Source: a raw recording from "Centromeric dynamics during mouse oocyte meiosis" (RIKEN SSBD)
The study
Confocal time-lapses of mouse oocytes in meiosis, on SUMO, PIAS ligases, Sgo2 and PP2A at centromeres, and on centromeric cohesion.

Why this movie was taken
It is one of a set of oocytes expressing tagged SUMO2 or SUMO3, in either a conjugatable (gg) or a non-conjugatable (ga) form. Going by the folder name, this one has SUMO2 ga, which should not be able to attach to target proteins, so it can be compared with gg. Green is the tagged SUMO; magenta is not named for this set and is probably H2B-mCherry (chromosomes). Each frame is a maximum projection of 10 planes 2.7 µm apart, so depth is lost and objects at different heights can overlap. 0.085 µm per pixel, field 30 µm. 112 frames, about 6.62 min apart, 0 to 734.4 min; the meiotic stage at time 0 is not recorded. It is one of two recordings in the session, probably consecutive parts. One frame is missing and black. Whole-field jumps are probably re-centring. Smoothed, gamma 0.8, fixed contrast per channel; a weak channel can show mostly background. Bleaching is uncorrected.
Question the movie was meant to answer (inferred): where is non-conjugatable SUMO2 relative to the chromosomes, and does its distribution or level change over the recording?

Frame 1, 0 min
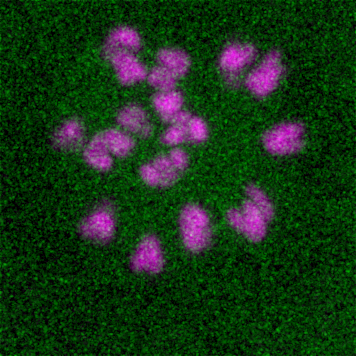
This is a mouse oocyte in meiosis I, in which 20 pairs of homologous chromosomes, held together as bivalents by crossovers and arm cohesion, must be captured by a spindle built without centrosomes, aligned and then separated. Cohesin at the centromeres has to survive that division, protected by Sgo2 and PP2A. SUMO normally acts by being joined through its C-terminal di-glycine to lysines on target proteins, by the E2 Ubc9 and often a ligase such as PIAS. The ga form should be unable to make that bond, so this oocyte probably serves as a control: any localisation that needs conjugation should be missing here.

The oocyte has already condensed its chromosomes into compact bodies about 3–4 µm long, most likely bivalents, marked by what is probably H2B-mCherry. They are scattered over roughly 20 µm, with no plate. That suggests early prometaphase I, before spindle forces have gathered them, though probably not immediately after nuclear envelope breakdown: in another oocyte of this set, filmed through breakdown, bivalents took roughly 40–80 minutes to become this compact. Fewer than 20 can be separated because the projection overlaps them.

SUMO2 ga is weak and diffuse, but modestly higher throughout the chromosome region than just outside it. It is no brighter over the bivalents than between them, with no clear centromeric foci or chromosome coating, so the whole former nuclear territory is enriched rather than the chromosomes themselves. In such a faint, noisy signal weak centromeric binding could still hide.

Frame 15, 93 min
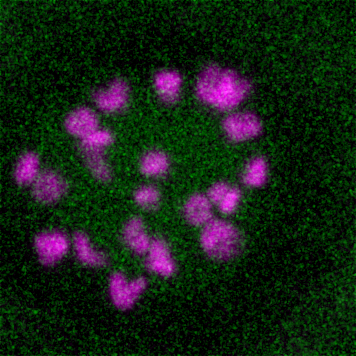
The bivalents are still in prometaphase, but they are being rearranged rather than gathered. They keep changing neighbours and orientation, and by 93 min many lie around a chromosome-poor interior, with two compact ones projecting near the middle. The group still spans about 21 µm and has formed no plate. In other mouse oocytes, microtubules first form a ball and chromosomes are moved onto its surface before a belt and bipolar spindle develop. That probably explains this layout, with the central bivalents perhaps above or below the ball, but no spindle is labelled here.

The SUMO2 ga enrichment in the chromosome region now stands out more: a shell just outside the chromosomes has dimmed to about half, while the interior has lost only about a fifth, still without centromeric foci. Soluble protein may have more accessible volume inside, while mitochondria and membranes crowding around the spindle region exclude it. Bleaching could lower the overall signal but would not easily widen this difference, so the pattern need not mean specific binding.

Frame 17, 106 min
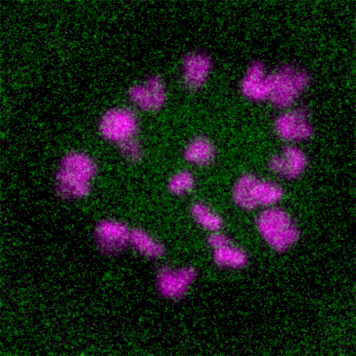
The bivalents are still in prometaphase, and over these 13 minutes they move mainly as a group. They keep their order around the chromosome-poor interior, with the two compact ones still inside it, and still span about 21 µm with no plate. The group shifts about 4 µm, which could simply be drift or oocyte movement. However, the bivalents on one side travel about 2 µm further than those opposite, so the assembly also rotates or shears slightly. That would fit chromosomes held on a common microtubule mass, though flow in the cytoplasm could also carry them.

Individual bivalents tilt and slide past neighbours: one overlapping pair resolves into two while others come to overlap. Several rod-shaped ones can be followed, but without kinetochore or spindle markers, their orientation cannot show whether homologues are attached to opposite poles.

SUMO2 ga stays diffuse, and its slightly brighter zone travels with the bivalents, so it belongs to the chromosome region rather than to a fixed pattern of illumination. Centromeric foci are still absent.

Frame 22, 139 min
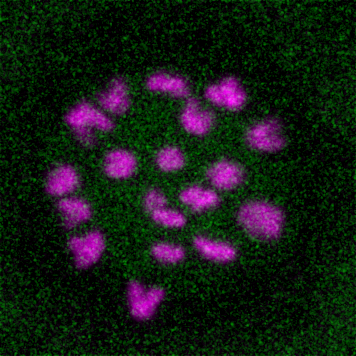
The bivalents are now moving individually, and some are entering the chromosome-poor interior. Measured against a central bivalent that partly cancels drift, one neighbour closes from about 5.6 to 3 µm between 112 and 126 min. Another approaches steadily from about 7.5 to 4 µm, and a third comes in mainly after 126 min. Probably dynein, kinesins or polymer pushing is carrying them over the microtubule mass, but in projection they could be crossing above or below it rather than entering. One V-shaped bivalent stays outlying, and there is still no plate.

About 19 or 20 bodies can now be separated, close to the expected 20 bivalents. One elongated body resolving into two is therefore more likely overlap clearing than homologues parting. Several rods lie roughly parallel, though not enough to define a spindle axis.

SUMO2 ga remains diffuse, without foci. It is lowest in a shell just outside the chromosomes and higher again farther out, which fits exclusion by surrounding organelles.

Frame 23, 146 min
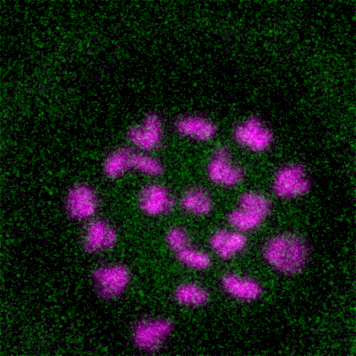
The bivalents remain in prometaphase, and little individual movement adds to a shared shift of about 4 µm. The dim SUMO2 ga shell moves with them, so this is more likely re-centring or oocyte drift than chromosome transport. With that removed, inner bivalents largely keep their neighbours. One closes by about 0.6 µm on the central reference bivalent, so the inward movement seen before 139 min has slowed. Two at the edge and the outlying V-shaped one slip 1–1.6 µm, mainly along the group's border, as chromosomes sliding over a microtubule mass might do.

A round body near the centre becomes two-lobed and about 4 µm long. Three separate bivalents lay in this neighbourhood at 93 min and only two could be told apart at 139 min, so the lobes are more likely two overlapping bivalents beginning to clear each other than one bivalent tilting or homologues separating. The outlying V becomes more compact, probably by tilting as microtubules pull or push on it. The group still spans about 20 µm with no plate, and SUMO2 ga stays diffuse, without centromeric foci.

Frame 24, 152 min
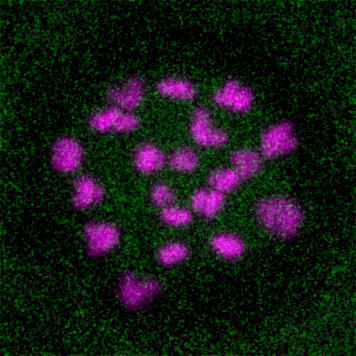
The bivalents are still in prometaphase and still held in a loose array. A shared shift of about 3.7 µm, again probably drift or re-centring, accounts for most movement; once it is removed, nearly all stay within about 0.6 µm of their former places. The slowdown in inward movement therefore continues, although one neighbour closes from about 3.5 to 3 µm on the central reference bivalent.

The clearest local change is the two-lobed body resolving into a brighter and a dimmer one, whose centres part to about 2 µm. Their unequal brightness favours two bivalents at different heights sliding apart in projection. Counting them separately gives 20 bodies, the number of bivalents expected, which supports overlap clearing over one bivalent being stretched; homologues separating is unlikely without a plate. Another bivalent, near the centre, opens into a clearer L, probably by tilting.

SUMO2 ga stays diffuse, without centromeric foci, and its dim shell again follows the chromosomes.

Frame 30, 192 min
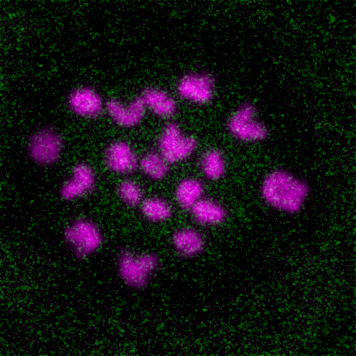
The bivalents resume a slow inward movement after the pause around 146–152 min, but the oocyte is still in prometaphase. Relative to a central bivalent, the once outlying V-shaped one closes from about 12 to 9 µm and another border bivalent from about 8 to 6 µm, gradually rather than in a jump. The array narrows by about 2 µm along one axis, yet lengthens by about 2 µm between two outliers on opposite sides. Spindle forces are probably drawing chromosomes in unevenly, though sinking or rising in depth could also shorten these distances. There is no plate.

The brighter and dimmer bodies that parted at 152 min stay distinct until about 178 min, when 20 bodies can still be counted. They then draw together and overlap by 185–192 min, leaving 19. Two bivalents passing at different heights explain this better than one bivalent opening and closing. Several others open into V shapes, without evidence of homologues separating.

SUMO2 ga is fainter, perhaps through bleaching, and still diffuse, without centromeric foci.

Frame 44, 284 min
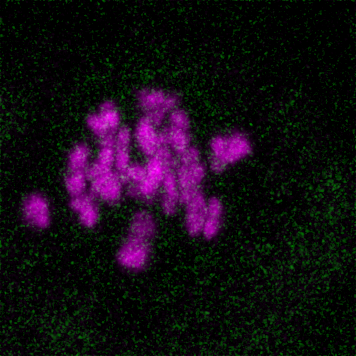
The bivalents now gather into a compact mass and align with one another, so the oocyte has probably moved into late prometaphase with a bipolar spindle taking shape. Between 205 and 238 min, inner bivalents draw together and rods turn toward a shared direction; gathering then speeds up after 251 min. The main group shrinks to about 13 × 12 µm, and several bivalents become slender rods about 3.5 µm long. Opposing pulls on homologous kinetochores probably orient and stretch them, although tilting into the image plane would look similar. The array also turns by roughly 25–30°, perhaps with the spindle or the whole oocyte.

Congression is incomplete: two outliers flank the mass, closing from about 20 to 17 µm apart, another lies beyond one end, and no narrow plate has formed. Crowding prevents counting, but no separating sets suggest anaphase. SUMO2 ga remains faint and diffuse, without centromeric foci, so chromosome gathering does not visibly recruit it.

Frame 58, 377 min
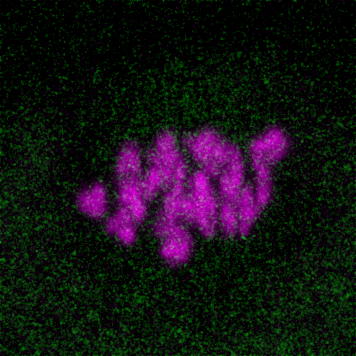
The bivalents are congressing toward a plate, so the oocyte is probably in late prometaphase, approaching metaphase I. The array shortens from about 15.5 to 12 µm along the direction of the rods, mostly by 344 min, but stays about 18 µm across. This flattening suggests that the spindle axis runs along the rods, with opposing pulls orienting homologues toward its poles. The bivalent that lay beyond one end joins the mass by about 318 min. The two flanking outliers close from about 17 to 14 µm by 364 min, then part to nearly 16 µm.

Rods are most parallel around 331–364 min, then several tilt by 377 min, suggesting that attachments are still being adjusted or the spindle is turning. The longest rods are probably bivalents overlapping end to end, and no homologue sets separate.

SUMO2 ga still forms no centromeric foci. A slightly brighter diffuse zone caps one pole-facing side, probably soluble protein within a spindle half. The surrounding cytoplasm also brightens, which bleaching cannot explain; a change in imaging depth could.

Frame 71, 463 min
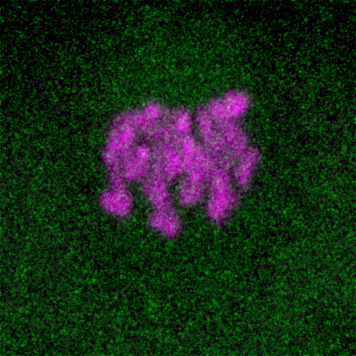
The bivalents draw in from the sides but do not flatten into a plate, so the oocyte is still probably in late prometaphase. The array narrows from about 18 to 13.5 µm across. Along the rods it varies between about 11.5 and 13.5 µm and ends near 12.5 µm, so the flattening seen before 377 min did not continue. Either congression is stalled or the spindle is tilted, which would spread a plate in projection.

The flanking outliers close from about 16 to 14 µm by 390 min, hold, then reach 12.6 µm at 463 min. One slides toward a pole-facing side as it meets the mass. Rods are most parallel around 423–450 min, then lose order, probably because bivalents are reorienting or the spindle is turning. No homologue sets separate.

SUMO2 ga rises throughout, perhaps through continued synthesis or a change in depth. From 404 min its cap becomes a clearer dome, fitting soluble protein in one spindle half. A small bright SUMO2 ga patch lies at the dome's far edge at 397 and again at 417 min, 10–12 µm from the array's centre, where a spindle pole would be expected; it is not held between or after these times. Centromeric foci remain absent.

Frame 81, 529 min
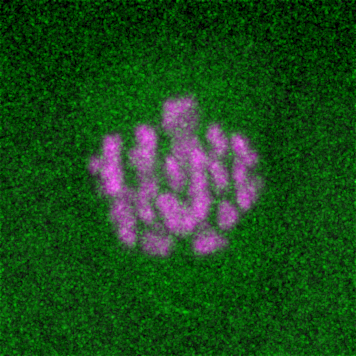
The bivalents turn into line with one another but still do not collect into a narrow band, so the oocyte is in late prometaphase I or nearing metaphase, probably with a bipolar spindle. Rods line up by 496 min, overlap again around 509 min, then separate clearly by 529 min, some appearing 4–5 µm long. Opposing pulls on homologues probably hold them along the spindle axis, although the longest may be bivalents overlapping end to end.

The array still spans about 13–14 µm along the rods, almost as much as across them. Incomplete congression could explain this, but so could a plate seen obliquely: tilt would spread it in projection and lay neighbouring rods out side by side without disturbing their parallel order. The flanking outlier joins the mass, while a bivalent on the pole-facing side slides about 2 µm sideways toward the midline by 509 min and stays there, still unaligned. Some rods now lie in two tiers, but with no chromosome-free gap or coordinated poleward movement, this is not convincing anaphase.

SUMO2 ga keeps rising broadly. Its diffuse dome persists beside the unaligned bivalent, still without centromeric foci, so chromosome alignment does not visibly concentrate it there.

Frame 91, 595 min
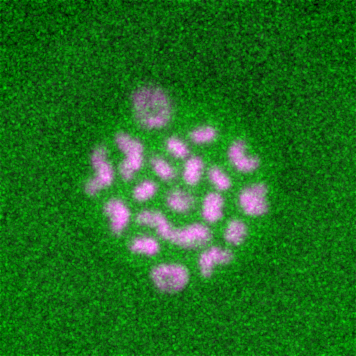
The bivalents turn end-on as the spindle, or the whole oocyte, rolls so that its axis probably points toward the viewer. Between 529 and 562 min the parallel rods shorten into compact bodies, mostly about 2 µm long, and spread into a rosette about 14–15 µm wide. Neighbours then largely hold their places, fitting a near-metaphase I plate seen face-on. About 20 bodies can be counted, so homologues have not separated. Smaller bivalents lie mostly inside, larger V- or ring-shaped ones around the rim. The openings probably reflect chromosome arms held by crossovers. One ring-shaped bivalent remains outside the rosette and may still be unaligned.

SUMO2 ga loses its one-sided dome and becomes a sharply bounded disc about as wide as the rosette, as soluble protein in a spindle viewed along its axis would. It is just as bright between bivalents as over them, so the spindle region is enriched rather than the chromosomes, and the paler look of the chromosomes reflects projected overlap rather than binding. Its overall signal rises further, without centromeric foci.

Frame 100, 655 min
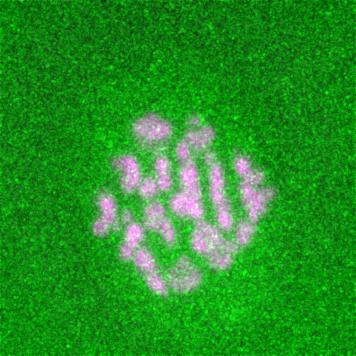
The spindle, or the whole oocyte, probably rolls back toward its side, so the face-on plate becomes oblique. The bivalents stay mostly compact until about 615 min, then lengthen together into parallel rods, mainly between 622 and 648 min, while broadly keeping their neighbours. This again suggests that they are held in one aligned array, near metaphase I.

The longest rods, about 6 µm, look like stretched or separating homologues, but can be traced back to neighbouring bivalents already distinct at 609 min that now overlap end to end. No chromosome-free gap opens, so anaphase is not evident. The large ring-shaped bivalent outside the rosette loses its opening and draws in: its separation from the ring opposite falls from about 14.5 to 13 µm. Tilting could explain this without real congression.

SUMO2 ga brightens further. By 648–655 min, diffuse brighter zones lie beyond both pole-facing sides, fitting soluble protein in two spindle halves coming back into view. At 648 min a compact SUMO2 ga patch also stands out at the far edge of one of them, about 11 µm from the array's centre, probably near a spindle pole; it is weaker at 655 min. Centromeric foci remain absent.

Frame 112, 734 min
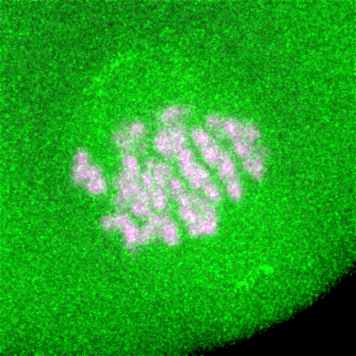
The bivalents form the clearest plate so far, so the oocyte has probably reached metaphase I, although alignment remains imperfect. As the spindle turns side-on, the array shortens along the rods from about 15 to 8–9 µm, reached at 708–715 min. One compact bivalent stays on the pole-facing side until 695 min, then merges with the band. By 734 min the array broadens to about 11 µm, and one bivalent lies apart at its edge from 728 min, so the plate is probably tilting again. No gap opens, and anaphase is not evident.

The cortex enters view from 708 min. Array-to-edge distance falls from more than 20 to about 15 µm, with one pole facing it. This fits pole-first spindle migration, which depends on actin in other mouse oocytes, but oocyte rolling or a depth change remains possible.

SUMO2 ga fills both spindle halves. Patches appear at the outer edge of one half and, clearly from 688 min, persist there as an arc. Weaker ones lie at the opposite edge at 681 and 708–734 min. The two sets are about 21–24 µm apart, as spindle poles would be, and they move with the array. Non-covalent binding at poles could explain them, as could aggregates gathered there. Centromeric foci remain absent.

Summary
In meiosis I, the oocyte gathers its bivalents on a spindle built without centrosomes, then turns them so that homologues face opposite poles. The spindle is unlabelled here, so its behaviour is inferred from the chromosomes.

From 0 to about 190 min, 20 bivalents lay scattered over some 20 µm, shuffling around a chromosome-poor interior and only slowly moving inward. Between 205 and 284 min they drew together and became parallel rods, which suggests that bipolar pulling had begun. Outliers joined until about 529 min, by which time the plate may already have been tilted. The array then rolled end-on, forming a rosette of 20 bodies at 562–609 min, and back toward its side by 655 min. The clearest plate, 8–9 µm deep, appeared at 708–715 min. By 734 min the array was deeper again, with one bivalent apart and the cortex nearby. No homologue sets separated.

SUMO2 ga faded until about 284 min, then brightened strongly.

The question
Mostly answered for distribution. SUMO2 ga is diffuse and enriched in the whole chromosome and spindle region: inside a dim shell (20–250 min), in a one-sided dome (404–529 min), in a disc filling the rosette (562–615 min) and in both spindle halves (734 min). It was never convincingly brighter over bivalents than between them, and no centromeric foci appeared. In an oocyte of the same session with conjugatable SUMO3, the tag coated the bivalents at metaphase I and formed bright chromosomal foci after anaphase, so such foci can be seen and probably need conjugation. A conjugatable SUMO2 oocyte at the same stage is still needed, and projection could hide weak binding.

The apparent level falls (0–284 min), then rises well above its start. Two other SUMO2 ga oocytes and the SUMO3 one also dipped and rose, with minima between about 230 and 370 min, so this is not peculiar to this oocyte or the ga form. Synthesis, bleaching and imaging depth could all contribute.

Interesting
1. *SUMO2 ga marks probable spindle poles.* Patches appear at one edge of the spindle region at 397 and 417 min, at one edge at 648 min, and at opposite edges 21–24 µm apart from about 681–708 min onward. Another SUMO2 ga oocyte also shows bright patches beyond its chromosomes at metaphase; a third shows no clear persistent ones. SUMO2 ga may bind pole proteins non-covalently, or aggregate there. Fairly sure of the position, unsure of the cause. Test: co-label pericentrin and tubulin, and mutate the SUMO surface that binds SUMO-interacting motifs.

2. *Anaphase does not occur in over 12 h.* Control mouse oocytes of one strain extrude the first polar body 7.5–9.5 h after nuclear envelope breakdown [PMC2082075]. SUMO2 ga does not always block it: another SUMO2 ga oocyte of this session entered anaphase at about 417 min, though it split into two large cells, while a third had not divided by 734 min. Late congression and unaligned bivalents may keep the checkpoint active here, or imaging may be harmful. Sure that none was seen, unsure why. Test: time uninjected, gg and ga oocytes from breakdown, measure securin loss, and inhibit Mps1.

3. *The spindle region holds more SUMO2 ga than the cytoplasm without conjugation.* Seen end-on (595 min) it is a sharp disc about as wide as the rosette and equally bright between and over bivalents. Exclusion of organelles around the spindle would do this to any soluble protein; weak binding to spindle proteins would be specific. Sure of the enrichment, unsure of the cause. Test: compare the tag alone and an inert fluorescent protein in single planes, with mitochondria and membranes labelled.

